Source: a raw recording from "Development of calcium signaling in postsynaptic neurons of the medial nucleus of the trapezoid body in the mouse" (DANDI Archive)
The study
The medial nucleus of the trapezoid body (MNTB) is an auditory brainstem relay of glycinergic neurons, each driven by a giant glutamatergic synapse, the calyx of Held. The authors image calcium in brainstem slices from mice aged one day to three weeks, spanning hearing onset at about day 12, while giving transmitter receptor agonists or electrical stimulus trains.

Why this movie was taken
It is one of many recordings comparing receptors and ages; here AMPA, an agonist of AMPA-type glutamate receptors, is applied to a slice from a postnatal day 14 mouse (sex unknown). Widefield GCaMP fluorescence brightens as calcium rises. Left: fluorescence at fixed contrast, not corrected for bleaching. Right: dF/F against the first 40 s, roughly corrected for bleaching (dark grey none, black -4.6%, white +13.9%). The clip runs 0 to 595 s in 100 frames, about 6 s apart (every second raw frame), pixels binned 4x4. Scale, drug dose and application time are not recorded. Motion is uncorrected and background not subtracted: on the right, paired light and dark edges suggest tissue movement, slowly darkening cells may be bleaching, and bands or uniform shifts may be optical.

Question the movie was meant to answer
Does calcium in MNTB neurons change when AMPA is applied at this age, and if so when, where and in which cells?

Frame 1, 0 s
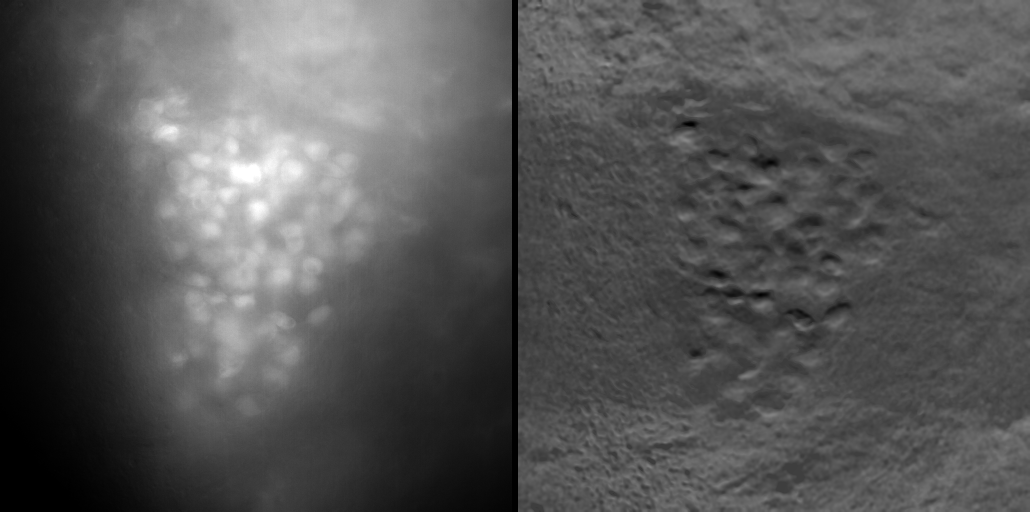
The MNTB here is a compact cluster of rounded principal neuron cell bodies, its GCaMP-bright somata packed into a wedge within dimmer, diffuse surrounding tissue. In the intact brainstem, a globular bushy cell in the opposite cochlear nucleus drives each neuron through one calyx of Held. Glutamate from the calyx opens fast AMPA receptors on the soma, the neuron fires with precise timing, and it releases glycine onto its auditory targets.

Applied AMPA bypasses the calyx and opens those receptors directly. Calcium could then enter through the receptors themselves, if they lack edited GluA2, and through voltage-gated channels opened by depolarization, while buffers, pumps and exchangers oppose the rise. At P14, about two days after hearing onset, other work describes faster AMPA receptors and stronger potassium conductances than in newborns, which might limit the response.

The neurons now appear to be at baseline. Some somata are brighter than their neighbours, but this may reflect GCaMP expression, depth or overlap as much as resting calcium. In dF/F no soma brightens as a whole; most carry a dark edge paired with a light one in the same direction, which indicates slight tissue displacement rather than calcium signalling.

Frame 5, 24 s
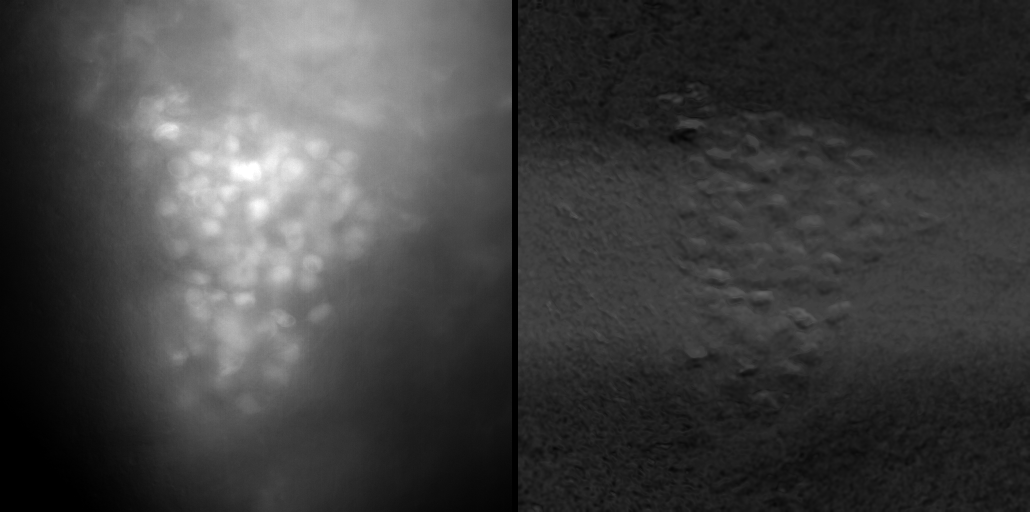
The MNTB neurons are still at rest, with no calcium response that can be separated from tissue movement. In dF/F, the edge of each soma that was dark at the start has become the lighter one across the whole cluster, passing through a nearly flat pattern at 18 s. A reversal shared by so many cells fits the slice drifting slowly in one direction, probably as it settles under perfusion, and strengthens the earlier reading of displacement. AMPA-driven entry should instead lift whole cell bodies, and the raw somatic pattern is essentially unchanged.

The tissue beyond both ends of the nucleus darkens, leaving a lighter band that crosses neurons and surrounding neuropil alike; because it ignores the nucleus's borders, it is probably optical rather than calcium falling in those regions.

Either AMPA has not yet reached the cells or any early rise is too small to see here. Resting calcium probably remains held by pumps and exchangers, though dF/F cannot measure its absolute level.

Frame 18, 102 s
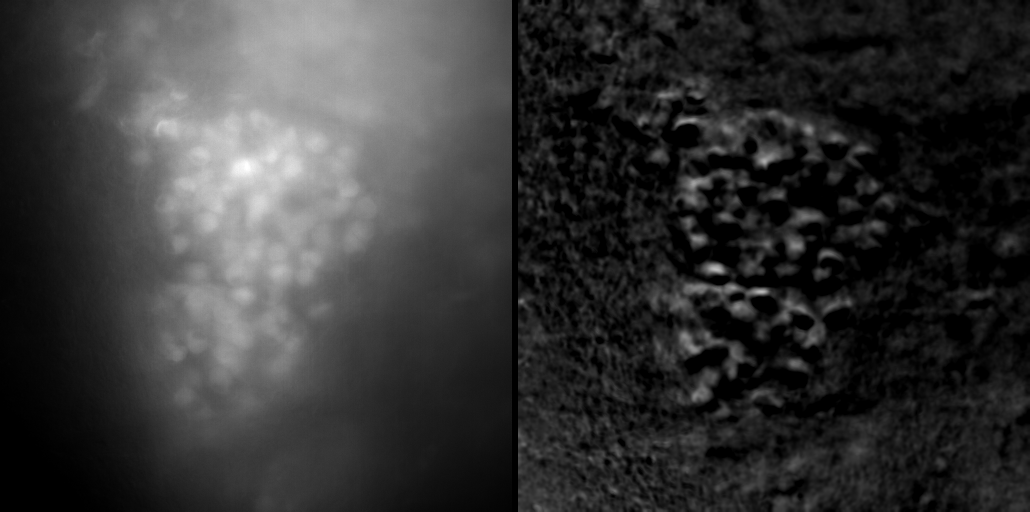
The MNTB neurons still show no calcium rise that can be told apart from movement. The light and dark edges of the somata strengthen steadily from 36 s in the same direction as before, so the slice keeps drifting. By 78 to 102 s, many cell bodies are dark with light crescents or gaps beside them, while the raw somata blur and lose contrast. This suggests they are also leaving the focal plane, their light spreading into the neuropil, rather than calcium falling in the somata and rising between them.

Surrounding tissue darkens too, so incompletely corrected bleaching may contribute. The dark ends at 60 s lighten again by 78 s, which supports an optical origin.

AMPA might move tissue by swelling neurons as sodium, chloride and water enter, but this gradual change continues a drift present from the start, so mechanical settling is simpler. A widespread, strong AMPA response is not evident; a small one could be hidden by the growing loss of somatic signal.

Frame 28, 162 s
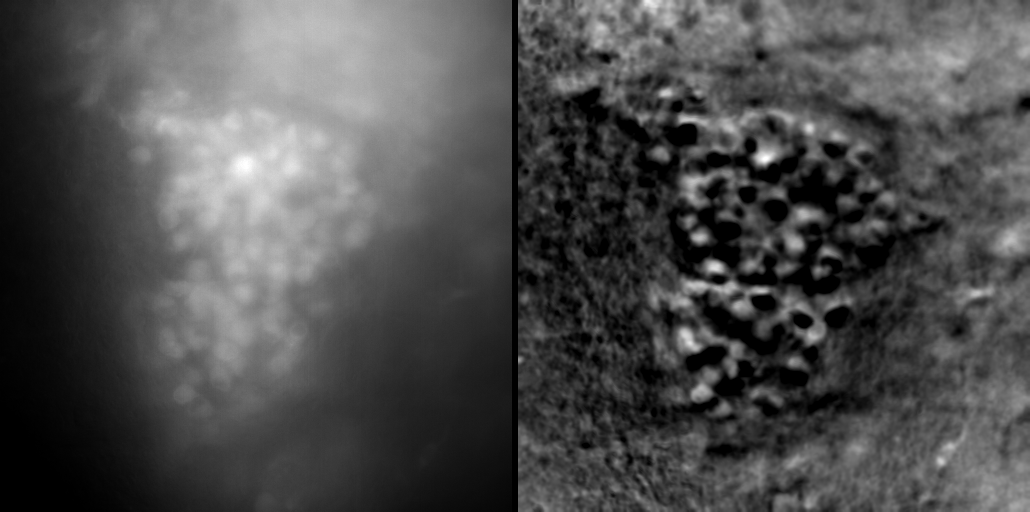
The tissue on one flank of the MNTB and beyond its broad end starts a diffuse calcium rise, the first plausible response to AMPA. That flank is flat until 150 s, then brightens by about 2% at 156 s and 4% at 162 s, with small streaks and patches rising inside it. The nucleus gains only about 1% and the opposite flank less than 1%. AMPA may be depolarizing neurites and neurons there, opening voltage-gated channels; four types are known in maturing mouse MNTB neurons (PMC3289649). Two other P14 slices in this dataset given AMPA also begin to brighten at about 140 to 160 s, which supports drug arrival. The ends of the field jump further at 162 s, but that extra part is a straight-edged band and optical.

Before this, one cell acts alone. At 132 s the brightest soma lights up as a whole, by at least 2.5% over its surroundings, falls by about half at 138 s and is near its former level at 144 s. Its neighbours and the slice do not jump with it, so a brief calcium transient, probably spontaneous, is likelier than movement. Its separate lasting light patch grows with the drift and says less about calcium.

Most other MNTB somata stay dark in dF/F, so a shared principal-cell response is not shown.

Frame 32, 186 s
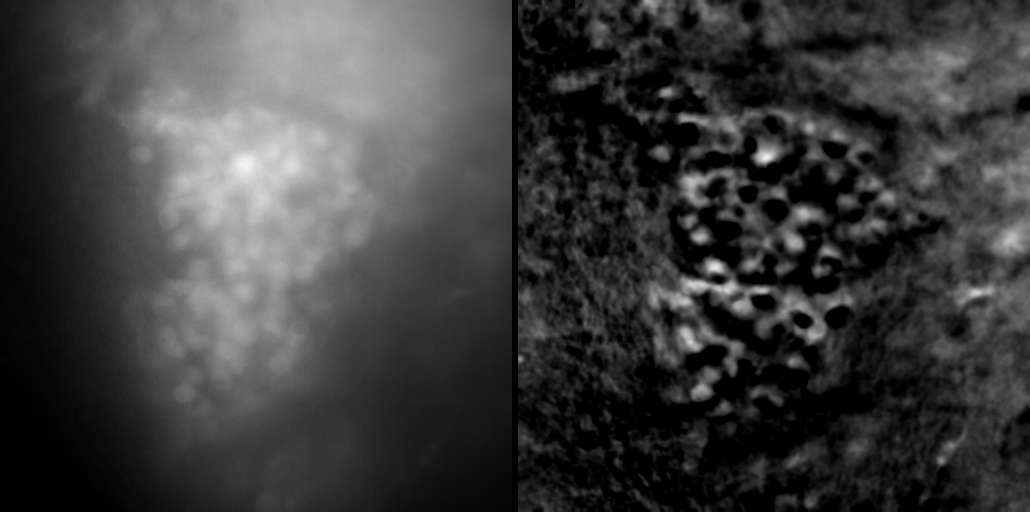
The diffuse rise beside the MNTB peaks and persists. The responding flank reaches about 5% above its earlier level at 168 s and is still about 3.4% up at 186 s, while the opposite flank is essentially unchanged. A rise within three frames followed by slow decline fits agonist-driven calcium entry opposed by clearance or receptor desensitization, although the tissue and its cells are unidentified.

The principal neurons do not lead it. Brightness in the nucleus climbs about 1% at 168 s and returns to its starting level by 186 s. The gaps between somata rise slightly more than the somata, so neuropil or scattered light from the flank could account for it. The brightest soma does not brighten again.

Between 180 and 186 s the tissue beyond both ends of the nucleus darkens by about 5% within one frame interval. This fall has the same straight-edged shape across the whole field, and the middle of the responding flank barely changes. It is therefore optical and separate from the slower rise, which it does not reverse. The slice creeps more slowly than before but has not stopped.

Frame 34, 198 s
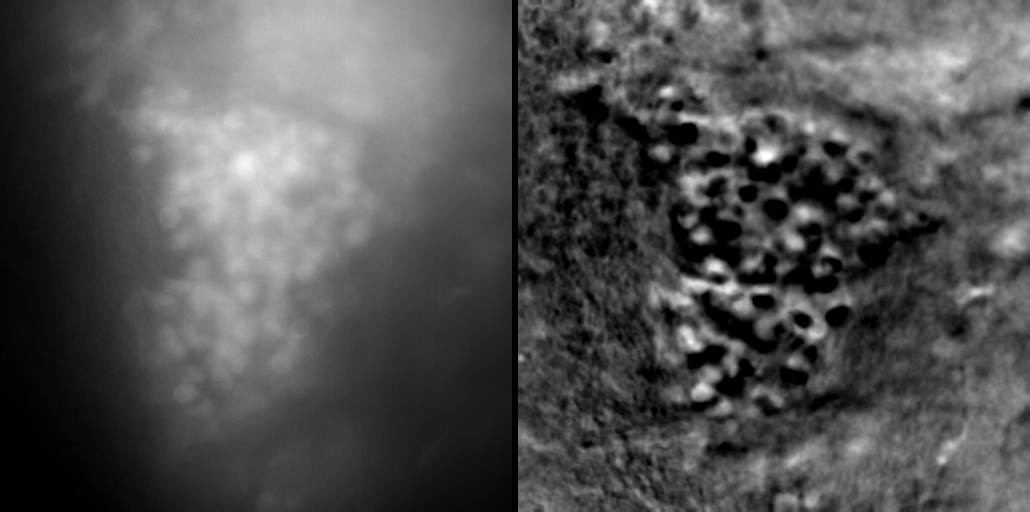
The calcium rise beside the MNTB holds, and the principal neurons add no response of their own. The responding flank is about 3.6% above its level before 150 s, close to its value at 186 s. Agonist still present and slow calcium clearance could both sustain it.

Between 192 and 198 s the tissue beyond both ends of the nucleus lightens again, undoing the drop at 186 s. The middle of the flank stayed raised through both steps, so this reversal belongs to the switching optical band and does not argue against the diffuse rise beneath it.

The nucleus also brightens by about 1.5% at this step, but the opposite flank gains about 1%, so most of the change is probably general illumination. The gaps between somata gain more than the somata. The bright streaks and thin process outside the nucleus stay lighter than their surroundings; lasting calcium is possible there, although refocused structures would look similar.

The slice has not settled: it moves again between 186 and 198 s. Persistent dark dF/F shapes mark baseline cell positions and cannot show stillness.

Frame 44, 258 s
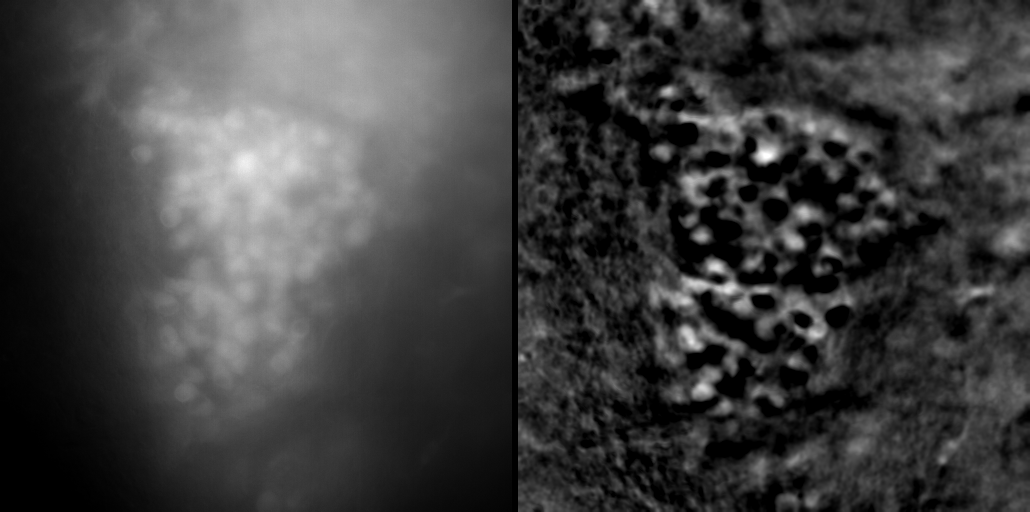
The diffuse response beside the MNTB holds for another half minute and then fades. The responding flank stays about 3% above its level before 150 s until 228 s. It drops at 240 s, when every region dims together, so part of that step is illumination. By 258 s its excess over the opposite flank is about 2%, roughly half of the excess at 168 s. Removal of AMPA, desensitization and calcium clearance could all contribute, but bleaching differences make the time course uncertain.

The nucleus may join weakly. Relative to the opposite flank it reaches about 2% around 216 s and falls to about 1% by 258 s. The gaps between in-focus somata rise about twice as much as the somata themselves, so this could be neuropil, deeper cells or defocused light rather than a somatic response. No group of somata brightens together.

The surrounding tissue also darkens by 210 to 216 s, recovers by 228 s and is dark again at 258 s; these straight-edged swings remain optical. The slice steps sideways at 234 s and keeps losing somatic contrast, while many somata sit at the black limit of the dF/F display, so a small cellular response could be hidden.

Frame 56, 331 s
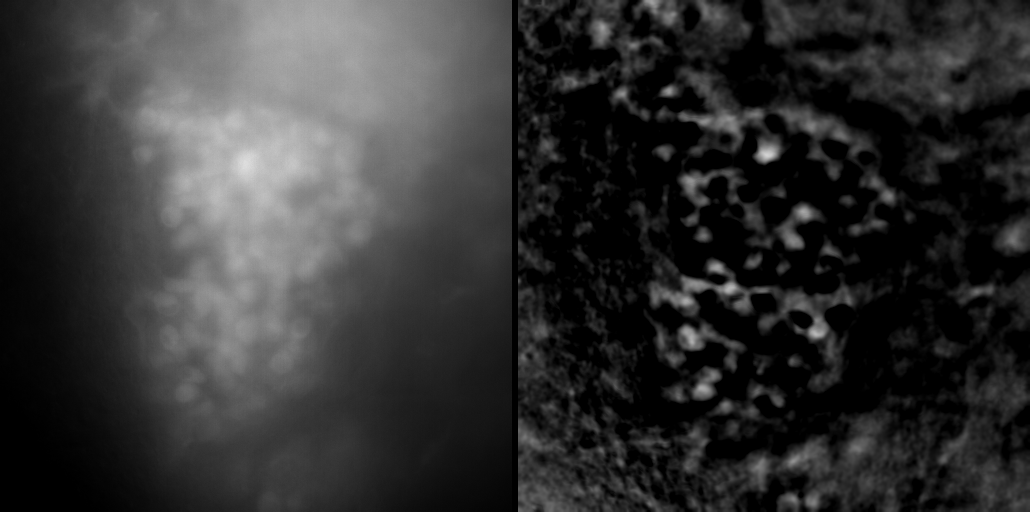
The MNTB principal neurons show no new calcium rise through 331 s. The flank that brightened earlier keeps an excess of 2 to 3% over the opposite flank. It is no longer clearly falling, but a lasting calcium tail cannot be separated from unequal bleaching over this minute.

The tissue beyond both ends dims at 270 s, recovers by 282 s, dims again through 307 s and recovers by 319 s, as in the earlier optical swings. Between 319 and 331 s the nucleus, the responding flank and both ends then lose about 2% together, while the opposite flank loses less. A drop shared by neurons, neuropil and separate tissue areas fits a change of illumination better than calcium clearance. Drug-driven acidification could dim GCaMP, but nothing here reports pH.

The slice is not still. It shifts sideways by about a tenth of a soma's diameter between 258 and 319 s and moves most of the way back by 331 s, producing paired edges in many somata. The brightest soma continues to lose contrast in the raw signal. Movement of this size could mask small somatic changes.

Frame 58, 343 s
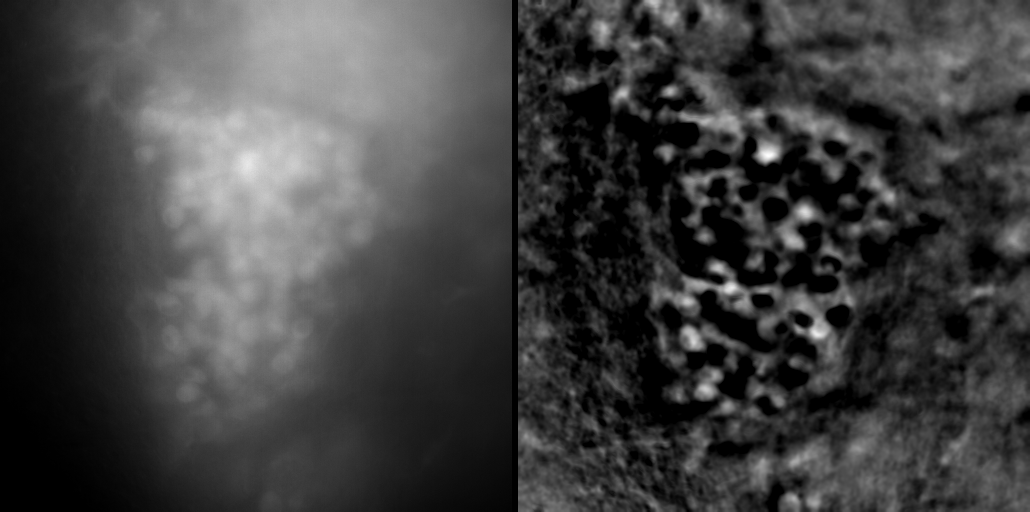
The MNTB principal neurons still show no calcium response of their own. Between 337 and 343 s the nucleus and the flank that brightened earlier both regain about 2%, and the opposite flank about 0.7%, within one frame interval. Sharing between receptor-bearing somata and diffuse tissue, and the reversal of the drop seen at 331 s, favour illumination over calcium entry.

The slice also jumps sideways in this same interval, by somewhat less than a tenth of a soma's diameter. Paired bright and dark edges appear across the whole nucleus, with no separate cell rising alone. The dark dF/F shapes look smaller because their rims rise above the display floor, not because the cells shrink, and they mark where somata sat in the baseline rather than where they are now.

The rapid recovery also weakens acidification or swelling as causes of the earlier drop, since pH and cell volume would probably recover more slowly. A small somatic rise could still be masked by this movement or by the display floor.

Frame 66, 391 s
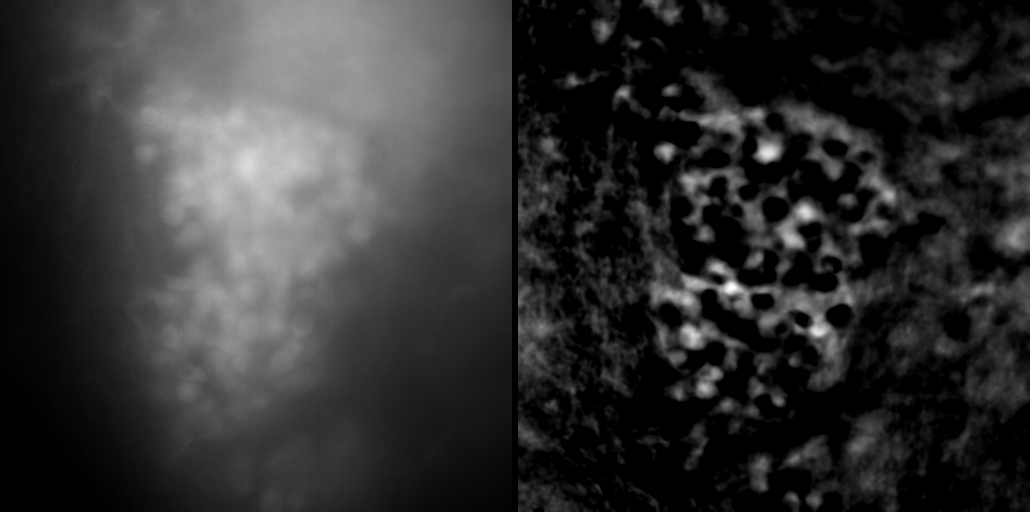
The MNTB principal neurons show no new calcium rise from 343 to 391 s, and no single cell body departs from its neighbours. The slice continues to drift by less than a tenth of a soma's diameter, and the brightest soma loses contrast in the raw signal, so the cells are slowly leaving focus even though the dF/F shapes look stable.

The surrounding tissue dims beyond both ends of the nucleus at 367 s, recovers by 373 s, then falls further between 385 and 391 s, while the middle changes much less. This is the familiar optical swing, and its drop within one frame does not suggest calcium clearance.

The earlier rise beside the nucleus suggests that AMPA has already reached the slice, so a weak principal-cell response needs a reason. In other work the calyx synapse switches around hearing onset from slow-gating GluA1-dominant to fast-gating GluA4-dominant receptors (PMC6961283). Such receptors might pass little steady current in sustained agonist, and potassium conductances and calcium buffering could limit the rise further. The frames cannot separate this from uneven drug access or from signal hidden by defocus and the display floor.

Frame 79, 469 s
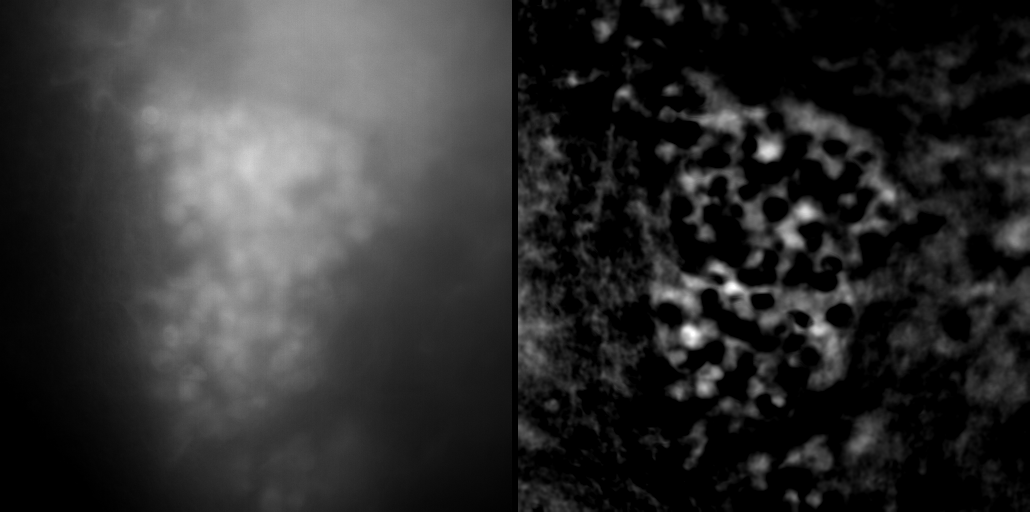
Single cell bodies in the narrower half of the MNTB now raise their calcium one after another, while the rest of the nucleus stays quiet. The first, a ring-shaped cell near the nucleus's edge, begins at 409 s and stands about 4.5% further above its surroundings by 421 to 427 s, then declines slowly to about 3% by 469 s. A close neighbour starts at about 421 s, gains nearly 4% by 439 s and holds most of it. A third cell starts around 445 s and gains about 2% by 469 s.

Each rise spreads over four or more frames and keeps to one cell body. The slice moves very little from 403 to 469 s and adjacent frames match equally well, so calcium is likelier than displacement or refocusing. The first cell was already a visible ring before it brightened, as expected when GCaMP is largely excluded from the nucleus.

These cells are probably principal neurons, but no marker identifies them. Their staggered starts, more than four minutes after the rise beside the nucleus, do not fit AMPA opening receptors on all cells at once. Delayed calcium loading in depolarized or stressed neurons is possible, as is spontaneous activity.

The surrounding tissue lightens at 403 and 433 s and dims at 445 and 469 s, continuing the optical swings.

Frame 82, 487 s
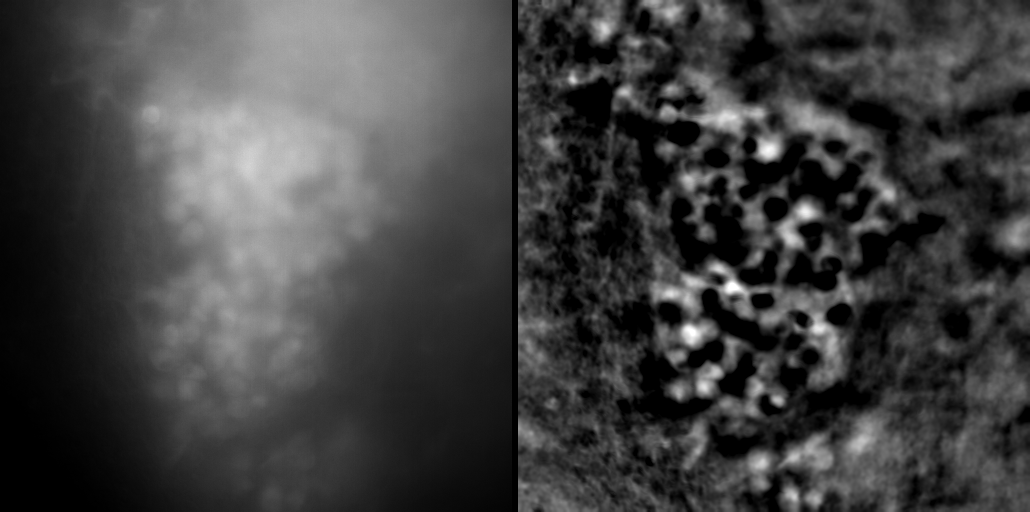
A single round cell at the edge of the MNTB's broad end is raising its calcium. It starts to brighten at 469 s, climbs at 475 and 481 s, and by 487 s has gained more than 3% over its surroundings. The whole cell body fills in as a bright disc, and the cells beside it do not follow. The slice does not move from 469 to 481 s, so the first part of the rise is well separated from displacement; the last jump is less clean.

The cells in the narrower half that rose earlier are at different stages: one keeps declining, its neighbour holds, and the third falls back. Each cell therefore follows its own time course. Delayed calcium loading after AMPA, or spontaneous activity in individual cells, fits this better than a wave or a synchronous receptor response.

Between 481 and 487 s the whole slice shifts by about a twentieth of a soma's diameter, and every region brightens by about 1%, with a larger gain beyond both ends of the nucleus. That shared lift is optical. The light cells and tapering process near the narrow end brighten with the neuropil around them, so no separate response is shown there.

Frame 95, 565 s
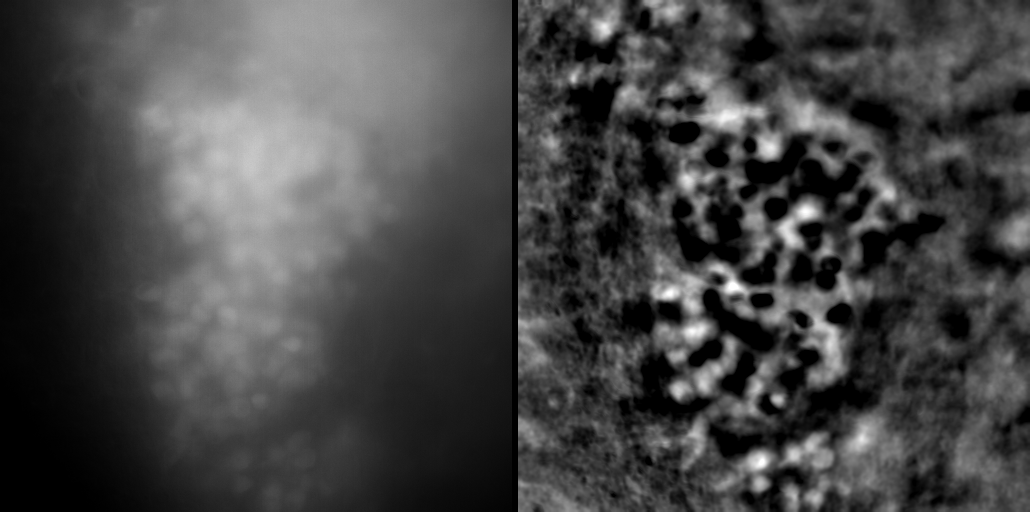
The MNTB cells that raised their calcium singly now recover at different rates. The round cell at the edge of the broad end peaks at 487 to 499 s, about 5% above its earlier contrast, falls to about half of that by 529 s and keeps declining through 565 s. In the narrower half, the first cell to rise is near its starting level by about 530 s and the third by about 505 s, whereas the neighbour between them stays raised by about 3%. Clearance over tens of seconds to minutes suggests prolonged entry or slow extrusion rather than a brief spike, although small slice movements and blur between 487 and 511 s add to the apparent decline.

One further cell, near the waist of the nucleus, begins to stand out and gains about 1% between 529 and 565 s. This may be calcium or a cell coming into focus. No group of cell bodies brightens together.

The tissue beyond both ends of the nucleus darkens at 511 s and recovers by 517 s, with smaller swings later. The lighter middle band has a straight edge that no cell boundary would explain, which supports uneven illumination. Beyond the narrow end, small rounded cells gain contrast gradually, as expected if they are coming into focus.

